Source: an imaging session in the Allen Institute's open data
# A motor cortex neuron that joined the task on trial 79

For 18 minutes, a mouse whose water depended on one neuron in its motor cortex made little use of that neuron. For the last six of those minutes the cell was almost silent. The mouse still collected 15 rewards in that time, because background fluorescence and noise were enough to work the apparatus. Then, just after the reward on trial 78, the neuron burst. From the next trial on, the mouse usually earned its water in about a third of the time.

Averaged over sessions, learning in this task looks like a rise over tens of trials. Here the rewarded neuron changed late and suddenly. Two other cells began to answer the start of the trial, each on its own schedule, while activity across the neighbours stayed level. The rewarded neuron gained more active time than any other cell, yet its timing remained unreliable.

## The circuit and the task

Layer 2/3 of primary motor cortex is a recurrent network of excitatory pyramidal cells, held in check by inhibitory interneurons. The pyramidal cells combine sensory, thalamic and frontal input and pass the result to the deeper layers that project to the brainstem and spinal cord. A brain–computer interface lets an experimenter decide which of these cells matters, and then watch how the animal finds it.

The mouse was a five-month-old, head-fixed male whose excitatory neurons made the calcium indicator GCaMP6s. Twenty-seven hand-picked cells were followed 125 µm below the surface, at about 19 frames per second, through 3.6 minutes of rest and 128 trials lasting 28 minutes. One was the conditioned neuron. The other 26 are called neighbours here, meaning only that they shared a field about 0.8 mm wide. How much training the mouse had already had is unknown.

On each trial a water spout withdrew and, 0.18 s later, a tone sounded; a "tone response" may answer either. Whenever the conditioned neuron's fluorescence exceeded a threshold, the spout stepped closer, about 0.07 s later. Brighter fluorescence made it step faster. If it covered 6 mm, about nine steps, within 10 s, a lick released water. The next trial waited until the cell was quiet. Every pause also held a slot for optical stimulation, but whether light was delivered is unknown.

Activity is given as ΔF/F, the rise above resting fluorescence, so that 1 means a doubling. The glow shared by all the cells has been subtracted, except in the two single-trial examples. A transient is a rise at least five times the noise, and a burst is a large transient. Seven late trials were unusable, mostly because the signal briefly dropped out.

In a study of this task across ten mice, conditioned neurons roughly doubled their activity within 40 trials, while most surrounding cells changed little (Daie and colleagues, 2026 preprint, PMC12991118). At trial 40, this mouse showed no sign of learning.

## 1. The neuron switched on late and suddenly

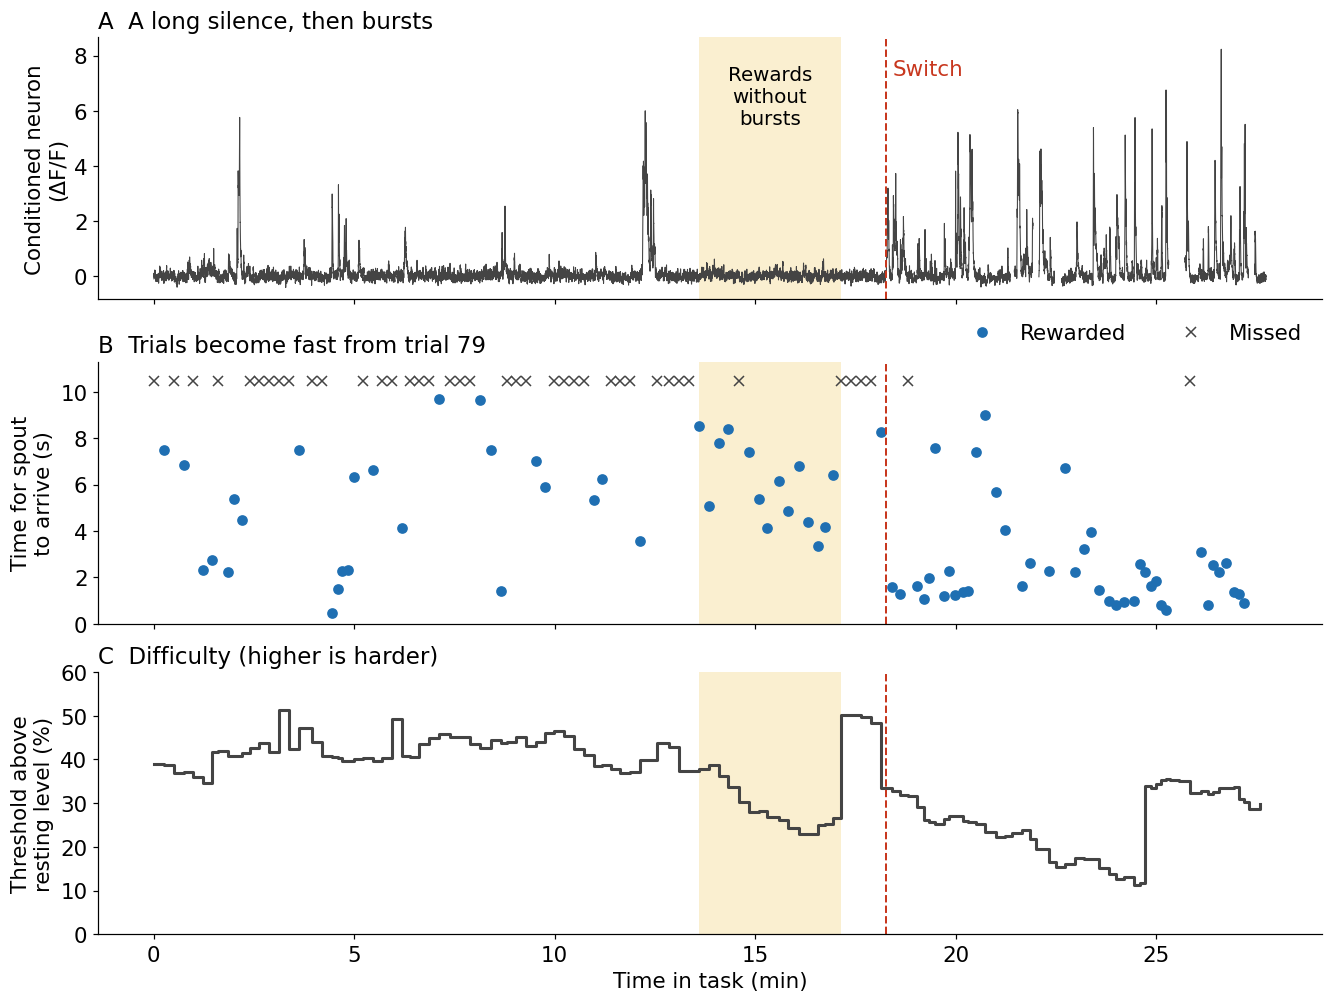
The mouse succeeded on 39 of the first 78 trials, with no trend in how long the trials took. It then succeeded on 41 of 43 usable trials. On successful trials the median time to bring the spout in fell from 5.4 s to 1.6 s, and rewards rose from 2.1 to 4.7 per minute.

The best dividing point lies between trials 78 and 79. A step explained 34% of the variance in the duration of left-out trials, against 28% for a steady ramp across the session. But a ramp beginning near trial 55 did as well as the step, so the suddenness is clearer in the neuron than in the behaviour.

The conditioned neuron went from 2.1 to 9.5 transients per minute. The share of time it spent active rose from 7% to 32%, the largest gain of any cell. Yet large bursts were nothing new to it. At rest before the task it had been active 19% of the time, mostly in one minute-long cluster, and had reached a ΔF/F of 6.

An easier threshold does not by itself explain the speed. In trials 57–73 the threshold sat about 28% above the cell's resting fluorescence, and none of 17 trials finished within 3 s, although eight earlier trials had. In trials 79–90 the threshold was much the same, and 10 of 12 did. Drift later narrowed the gap to about 11%, but after the threshold was raised again, 12 of 14 trials were still that fast.

A cell that can already burst need not have become more excitable. An input able to drive it may simply have begun to arrive more often, and during trials.

## 2. A silent neuron earned a run of rewards

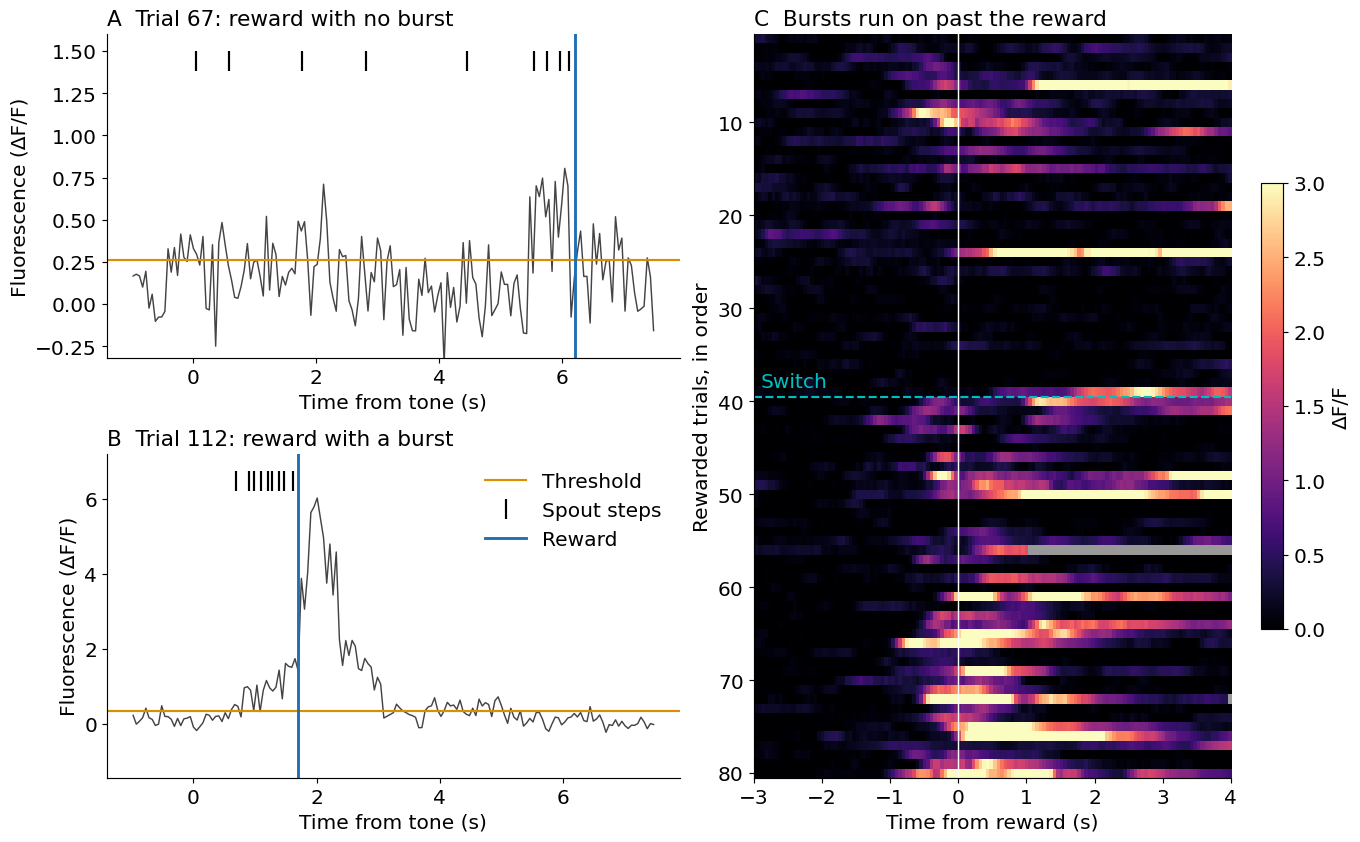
Early rewards mostly did involve the cell. In trials 1–58, a transient preceded the spout's arrival on 16 of 24 rewarded trials. Transients appeared on only 2 of the 39 misses before the switch. Those 16 pairings of activity and water produced no lasting increase.

Then success rose from 41% to 14 of 15 in trials 59–73, which looks like learning. But none of the 15 rewards in trials 59–78 was preceded by a detectable transient. The spout crept in over several seconds on small flickers, as in panel A. A more lenient criterion finds a transient before just two of these rewards, including the one shown.

Two things made this possible. The cell's resting fluorescence had drifted up towards the threshold, part of a field-wide brightening of about 22% over the session. And the light collected from a cell body includes light from the surrounding axons and dendrites, the neuropil, which brightens when the local network is active. Between transients, the conditioned neuron's signal followed the glow shared by the other cells, with a correlation of 0.63. Two-thirds of the spout's steps in this run came when that glow was above its median.

Isolated spikes may have helped too. Imaging of this kind often detects fewer than 10% of single spikes (eLife 2021, PMC8060029). Either way, the mouse was being paid without making the cell burst.

The run ended when the threshold was raised to 50% above rest, and the mouse missed four trials in a row. The threshold was lowered again on trial 78, the mouse won slowly, and the bursts began. It is tempting to think that losing an easy income made the animal try something new. That is a guess from a single occurrence, and earlier runs of four or five misses had led to nothing lasting.

## 3. Much of the bursting came too late to move the spout

After the switch, the conditioned neuron produced a transient around 36 of 41 rewards (panel C above). In 33 of these it began before the spout arrived, with a median lead of 0.6 s over all 36. But in 24 it peaked only after the water had been delivered. The median peak came 0.3 s after reward.

The indicator's slow decay accounts for only part of this. For decay times between 0.6 and 1.5 s, about 45–65% of the inferred activity between the tone and three seconds after reward came when the spout had already arrived.

Burst size varied widely. Peaks ranged from 0.6 to 8.2 ΔF/F, with a median of 1.9, and one trial's peak said nothing about the next (correlation 0.05). The spout reached top speed at about 2. The neuron passed that level on 19 trials, but on only 10 did it do so in time to matter.

Water and licking were not always enough to drive the cell. It stayed quiet after 13 of the 14 rewards in trials 59–77, and did not rise during 23 bouts of unrewarded licking. In contrast, one neighbour rose after 84% of rewards, by about the same amount before and after the switch (0.97 and 0.89). But the conditioned neuron's burst on trial 78 began after the water came, and on 16 of the 41 later rewards it rose afresh within 1.5 s of the water.

Some of the late activity may be a burst running its course, sustained by recurrent excitation or a continuing movement. Some may be a newly acquired response to the arriving spout or to drinking. Because the cell itself brings the spout in, the two are hard to separate.

## 4. A neighbour answered the tone more reliably than the rewarded cell

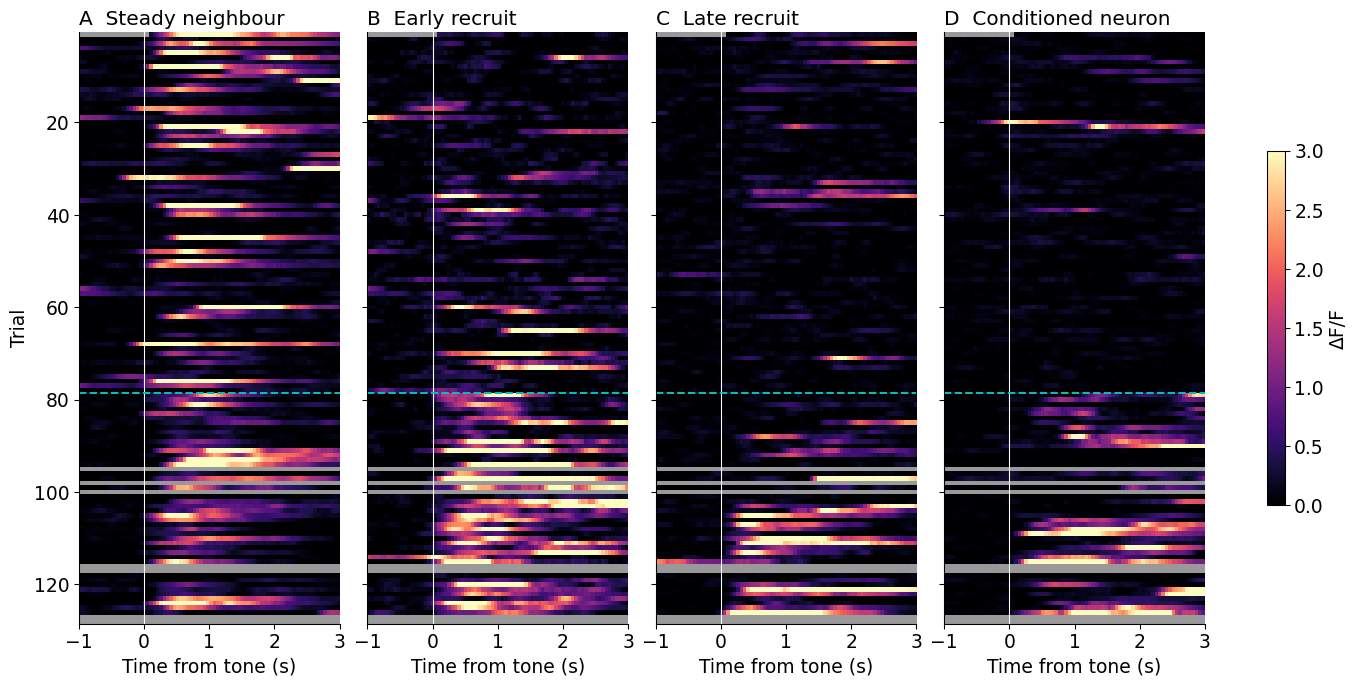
The neighbours did not become more active overall. They spent 17% of the time in transients before the switch and 16% afterwards, with gains in some cells offsetting losses in others.

Comparing only trials that followed a reward, four of the 26 neighbours clearly changed their response in the 1.5 s after the tone. Two rose and two fell, although one fell only because it had become more active before the tone. The strongest riser, the early recruit, went from 0.33 to 1.61. The conditioned neuron went from 0.06 to 0.63, and responded on only 16 of 43 trials after the switch. Two cells that responded strongly from the start did not change; one is the steady neighbour in the figure. Grey rows are unusable trials.

The cells joined on different schedules. The early recruit responded on 4 of the first 58 trials, on 6 of the next 20, and on 33 of 43 after the switch. It therefore seems to have begun changing while the conditioned neuron was still silent. The late recruit responded on only 2 of 21 trials just after the switch, then on 13 of 22 from trial 103 onwards.

The conditioned neuron itself relapsed. In trials 91–102 its response to the tone vanished, averaging 0.01, and the median trial slowed to 4 s. The response returned for the last 22 usable trials, averaging 0.86. Throughout the relapse the early recruit kept responding, at 2.0. Its activity therefore did not depend on a fast spout or an early reward, and it was not enough to make the conditioned neuron fire. From trial to trial after the switch, the two cells were uncorrelated (0.04).

These neighbours also came first within a trial. The two recruits and the two steady responders reached half their peak 0.3–0.4 s after the tone. The conditioned neuron took about 0.55 s.

The neighbours' responses alone place the best dividing point at trial 79, just as the behaviour does. That precision rests on the early recruit, though. Without it the dividing point moves to about trial 100, so the circuit did not flip as one unit.

Activity before the tone carried less information. The neighbours' first second after the tone separated held-out trials from before and after the switch with a score of 0.90, where 0.5 is chance and 1 is perfect. The preceding two seconds scored only 0.64. No cell's activity before the tone reliably predicted how fast the trial would be. Daie and colleagues found that connectivity changes concentrate in cells active before the trial, but this small sample shows little sign of a changed preparatory state.

One guess is that reward strengthened inputs arriving at trial onset. If so, it did so selectively: only two neighbours gained, at different times, and the shared glow's response to the tone hardly changed.

## 5. Five cells fired together in spells

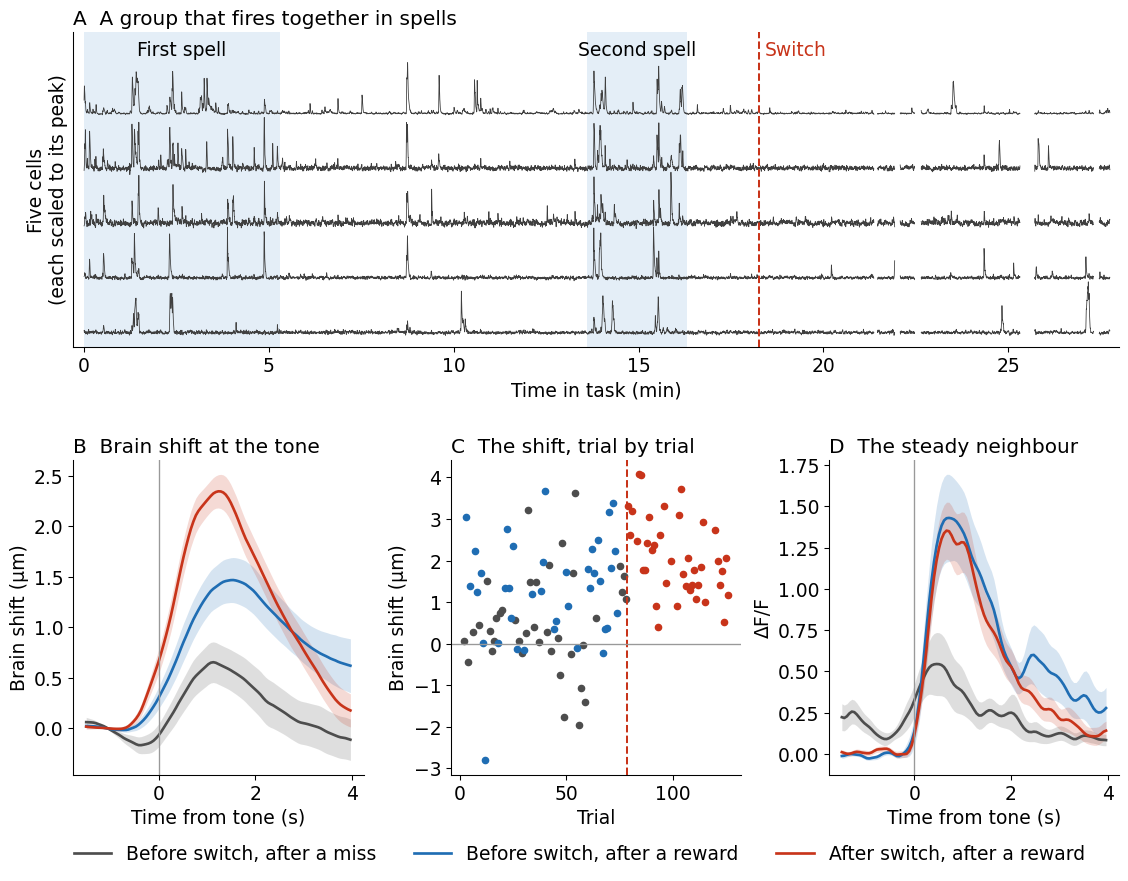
Most pairs of cells were unrelated, with a median correlation near zero. Five neighbours, picked out after the fact, were an exception (panel A). Before the switch their median correlation was 0.46. At least three of the five were active together 6.4% of the time, against 0.8% expected by chance. These episodes came at varied points in the trial, lasted up to 13 s, and seldom included the conditioned neuron.

Most fell in two spells. The group was jointly active for 12% of the first five minutes, and for 15% of a three-minute stretch that ended on trial 69. After the switch the figure was 0.6%, and without large joint episodes the correlation dropped to 0.07. But the group had been almost as quiet, at 1%, for the eight minutes between its spells, so its silence cannot be tied to the switch.

The brain shifts slightly in the skull when a mouse moves its body, and during these episodes it sat about 1 µm to one side. The five cells may share an input that accompanies an occasional action, such as a change of posture.

## 6. Movement at the tone grew, but did not predict the bursts

The brain also shifted after the tone. On trials that followed a reward, it moved by 1.2 µm before the switch and by 2.0 µm afterwards (panel B). Earlier drinking does not explain this, since the difference remained on trials with no lick in the first 2.5 s. The shift was sampled only about once a second, so its apparent rise ahead of the tone means little.

Its course differed from the conditioned neuron's (panel C). It began to grow around trial 70, while the cell was silent, and peaked at 2.8 µm in trials 79–90. It had eased to 1.8 µm by the last trials, when the cell responded most strongly.

Licking hardly changed, at a median of 11 licks per rewarded trial before and 12 after. The mouse typically took the water 0.1 s after the spout arrived, so it was tracking the spout closely throughout.

Could the shift itself have faked the bursts? That is unlikely. Among trials with a shift above 1 µm, the conditioned neuron's tone response was 0.07 before the switch and 0.62 after. After the switch, shift size was unrelated to burst size (correlation −0.02) and to trial duration (−0.04). Resting fluorescence across the cells changed by only about 2% over the switch.

The mouse probably moved more vigorously at the start of each trial, which the interface allows. But the size of that movement did not set the cell's output. Whether some particular action drove the bursts cannot be told from these measurements.

## 7. One neighbour's response depended on the previous trial

Before the switch, rewards and misses were equally common, which exposes the influence of the previous trial. The steady neighbour responded to the tone with 1.10 after a reward and only 0.26 after a miss (panel D). Two other cells leaned the same way, although one of them mainly because it was already active after misses. The brain shift was also larger after a reward, 1.2 against 0.5 µm.

The spout withdraws further after a reward, which might make a stronger stimulus. But after near misses, when it had come at least two-thirds of the way, the steady neighbour's response was still only 0.14. The difference also survived allowance for movement size and time in the session. The longer pause after a reward, about 7 s against 5 s, remains a possible cause.

This effect did not reach the conditioned neuron, whose response was 0.06 after a reward and 0.10 after a miss. Nor did it clearly improve performance. Success was 61% after a reward and 41% after a miss, a gap that could be chance (p = 0.11) and came mostly from the run of background-driven rewards.

Reward may have raised the animal's readiness to act on the next tone. If so, readiness was not enough to engage the conditioned neuron, which stayed almost silent through ten rewards in a row.

## What the session suggests

In this one mouse, good performance arose in two ways: first from background signal while the chosen cell was quiet, and then with real bursts. Success rate alone would have dated the neuron's change 20 trials too early. Abrupt improvements accompanied by changes in prefrontal activity are also known from rats learning maze rules (Nature Communications 2018, PMC5992197).

The animal came to draw on bursts the cell could already produce, but the session cannot show whether local synapses changed. With one switch and no direct measure of arousal, a lasting change in alertness or posture remains a serious alternative to learning. The new tone responses were sparse, yet not confined to the rewarded neuron. That cell gained the most active time, while a neighbour with no control over the spout ended up answering the tone about twice as often.

